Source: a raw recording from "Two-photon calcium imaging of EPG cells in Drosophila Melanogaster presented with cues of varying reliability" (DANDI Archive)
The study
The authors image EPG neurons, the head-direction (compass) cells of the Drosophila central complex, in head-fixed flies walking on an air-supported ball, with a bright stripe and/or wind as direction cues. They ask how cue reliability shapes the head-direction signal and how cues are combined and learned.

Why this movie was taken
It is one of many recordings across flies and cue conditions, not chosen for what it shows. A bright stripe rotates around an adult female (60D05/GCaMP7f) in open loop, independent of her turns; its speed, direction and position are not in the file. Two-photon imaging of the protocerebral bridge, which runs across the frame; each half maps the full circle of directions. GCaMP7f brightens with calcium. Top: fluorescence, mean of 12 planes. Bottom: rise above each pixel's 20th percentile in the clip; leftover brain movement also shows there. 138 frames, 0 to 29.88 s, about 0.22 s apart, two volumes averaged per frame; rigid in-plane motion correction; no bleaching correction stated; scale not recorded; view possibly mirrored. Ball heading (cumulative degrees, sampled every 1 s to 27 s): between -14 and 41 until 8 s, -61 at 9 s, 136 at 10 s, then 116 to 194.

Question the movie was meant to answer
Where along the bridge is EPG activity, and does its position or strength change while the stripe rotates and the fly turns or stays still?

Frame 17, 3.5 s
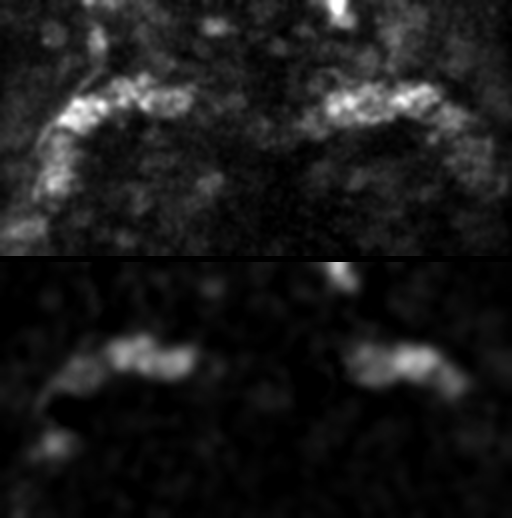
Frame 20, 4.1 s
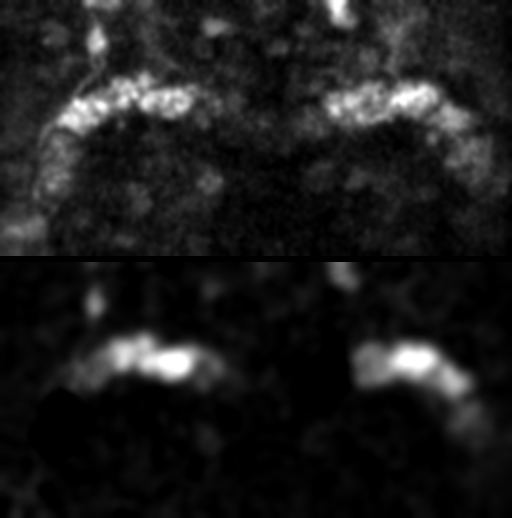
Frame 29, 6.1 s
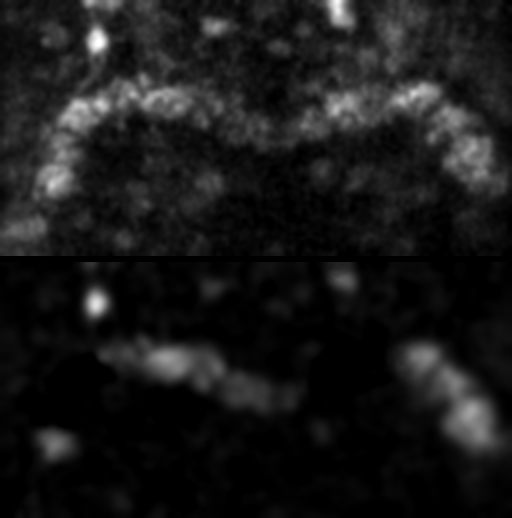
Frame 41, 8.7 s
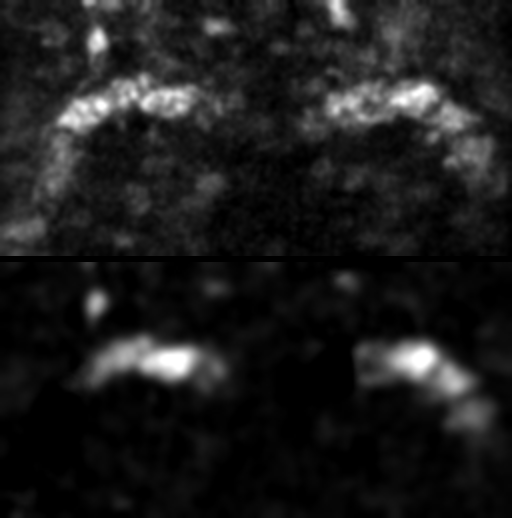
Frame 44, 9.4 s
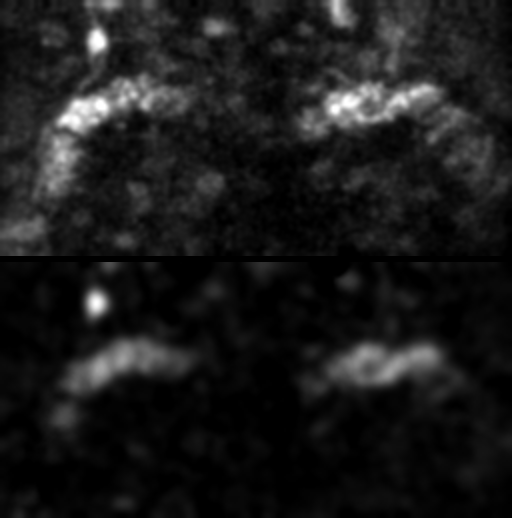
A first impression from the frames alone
The resting heading between tip visits may follow the fly's turns while the tip visits do not. Seen: the position the bump falls back to changes. It lies about three glomeruli from the tip at 4-8 s, about two at 11-17 s, one further away at 18.8 s, only about one at 20-23 s, and moves inward again by 26.8 s. From the ball samples, the shift toward the tip goes with increasing heading (about +197 at 9-10 s, +31 at 19-20 s) and the shift away with decreasing heading (164 or 165 to 137 at 17-18 s, 177 or 178 to 160 at 26-27 s). The direction agrees in all four cases, although sizes do not match and tip visits overlap them. Inference: two signals may share one ring, with self-motion setting a slowly updated resting heading and the stripe pulling the bump off it once per cycle. Displacement compared second by second would hide this because the visual swing dominates.

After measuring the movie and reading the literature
Fly compass resting place moves; turns partly match
While a stripe circled one fly and repeatedly nudged its internal compass, the place the compass returned to changed during the clip, but only some of those changes lined up with the fly's own turns, so one 30-second recording does not show that turning caused them.

The decisive test could not be run. The file has no stripe angle, heading comes once a second, and only two trials of this fly are available. What follows rests on substitutes.

A fly's compass bump is moved by vision and by her own turns. Here a stripe circled regardless of her turns. The first reader proposed that tip visits are visual while the place the bump falls back to follows turning.

Seen, in this one clip: the resting place moves. It is about 140-153 deg at 1.7 s, 220-250 at 3.5-6 s, 145-172 at 11-17 s, 80-115 at 20-23 s, and 195-213 at the end. Both bridge halves agree (0.97), so projection or motion is unlikely to have made this. Tip visits come every 1.9 s, probably the stripe's period, as the bump in two other movies cycles at 1.90-1.94 s.

The link to turning is mixed. All four events chosen by the first reader have one sign, but of all 13 one-second turns of 14 deg or more only 8 do. After 17 s it is 5 of 5, yet no-turn windows drift 8-27 deg, about as much as most of those responses. After 14 s, a window chosen after seeing the trace, 1-s changes correlate at -0.81 or -0.74 (n=12); before 9 s there is nothing; over 11-26 s levels do not correlate. Dropping one large turn reduces the cycle-level correlation from -0.70 to -0.25. At the same heading the rest position differs: 62-116 at about 22 s, 160-172 at 24.6 s. The whole-clip sign reverses with the baseline, and a gain of +1 fits nearly as well as -0.7. So analysis choices could produce or erase the relation.

Two results favour it. In another fly, 6 of 7 large steps moved the bump opposite to heading, the sign the Methods describe. A pooled fit over five open-loop movies prefers -0.7 (p=0.017; 0.050 without this movie). But 0 of 4 other open-loop movies shows it alone, including the same fly's.

I conclude that self-motion may contribute in this clip (about 0.5, largely from prior knowledge), together with drift of a poorly anchored bump. Cause and mechanism are untested. The nearest paper is the source itself, whose model already combines angular velocity and vision in one ring; EPG tracking in darkness is also known. Open-loop responses are in its Extended Data Fig. 7, not viewable here. What remains possibly new is only the split into a turn-following rest and stripe-locked excursions, and this recording does not establish it.

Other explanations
(a) Spontaneous drift or jumps of a weakly anchored bump, aligned with turns by chance. FOR: same heading with different rest (22 v 24.6 s); drift of 8-27 deg in no-turn windows, as large as most turn responses; 8 of 13; 4 picked events. AGAINST: late covariation and sign matching the control fly; linear drift explains 13-26.9 s slightly less well than gain -0.7 (R2 0.882 v 0.898). About 0.35. 
(b) Changing stripe influence or bump amplitude shifting the averaged phase. FOR: amplitude varies several-fold and is weak at 14-26 s, where the correlation is best. AGAINST: rest frames themselves differ. About 0.12. 
(c) Imaging or processing. Mean projection and rigid correction move both halves together poorly as an explanation: the two halves agree at 0.97 and brightness has no monotonic loss. So processing is unlikely to make the rest changes. But averaging two volumes, the 20th-percentile (or my own) baseline, 30-s excerpting and 1-s heading could make or erase the RELATION to turns: its whole-clip sign reverses with baseline. About 0.03 for the rest changes. 
(d) Ball-tracking error at +197 in 1 s: not testable.

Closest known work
Nearest: PMC12321575 (opened, passages): same data set and principle, self-motion and vision in one ring with individual weighting. Left as possibly new is only the within-cycle split into a turn-following rest and stripe-locked excursions, which my tests do not establish. PMC5440168 (opened, passages): EPG bump tracks heading in darkness by angular-velocity input; no open-loop conflict in passages read. PMC9286743 (opened, passages): model of path integration; cites a fly gain curve flat for small turns. PMC11365315 (opened, passages): simulation of cue conflict, citing 2015 fly experiments with varied coupling. PMC12724720 (opened, passages): landmark and self-motion pathways jointly update the bump. Seelig and Jayaraman 2015 not in the open collection: lead only.

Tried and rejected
Corrected from my first version: the phase rise at 5.9-6.6 s and the 3.3-3.5 s jump are the start and end of tip visits (tip lit in frame 31), so they are not clean evidence of rest moving without turns and are withdrawn; same-heading comparisons replace them. Also: whole-vector periodogram in main (stripe part only R2 0.07-0.09). Stripe harmonics plus exp(i g heading): main alone R2 0.593 v 0.388 (lag -0.5 s; 0 of 48 surrogates exceeded it) but rests largely on one step, and dR2 falls from 0.105 to 0.053 as a physiological lag of 0.6 s is imposed. Pooled fit with main cut to after 10.2 s: dR2 0.078 at -0.6, no surrogate test. Other stripe periods and lags in 15982088 kept -0.7 for the whole clip; segments, tested at 5.5 s only, did not agree. The 14-s start of the late window was chosen after seeing the trace.

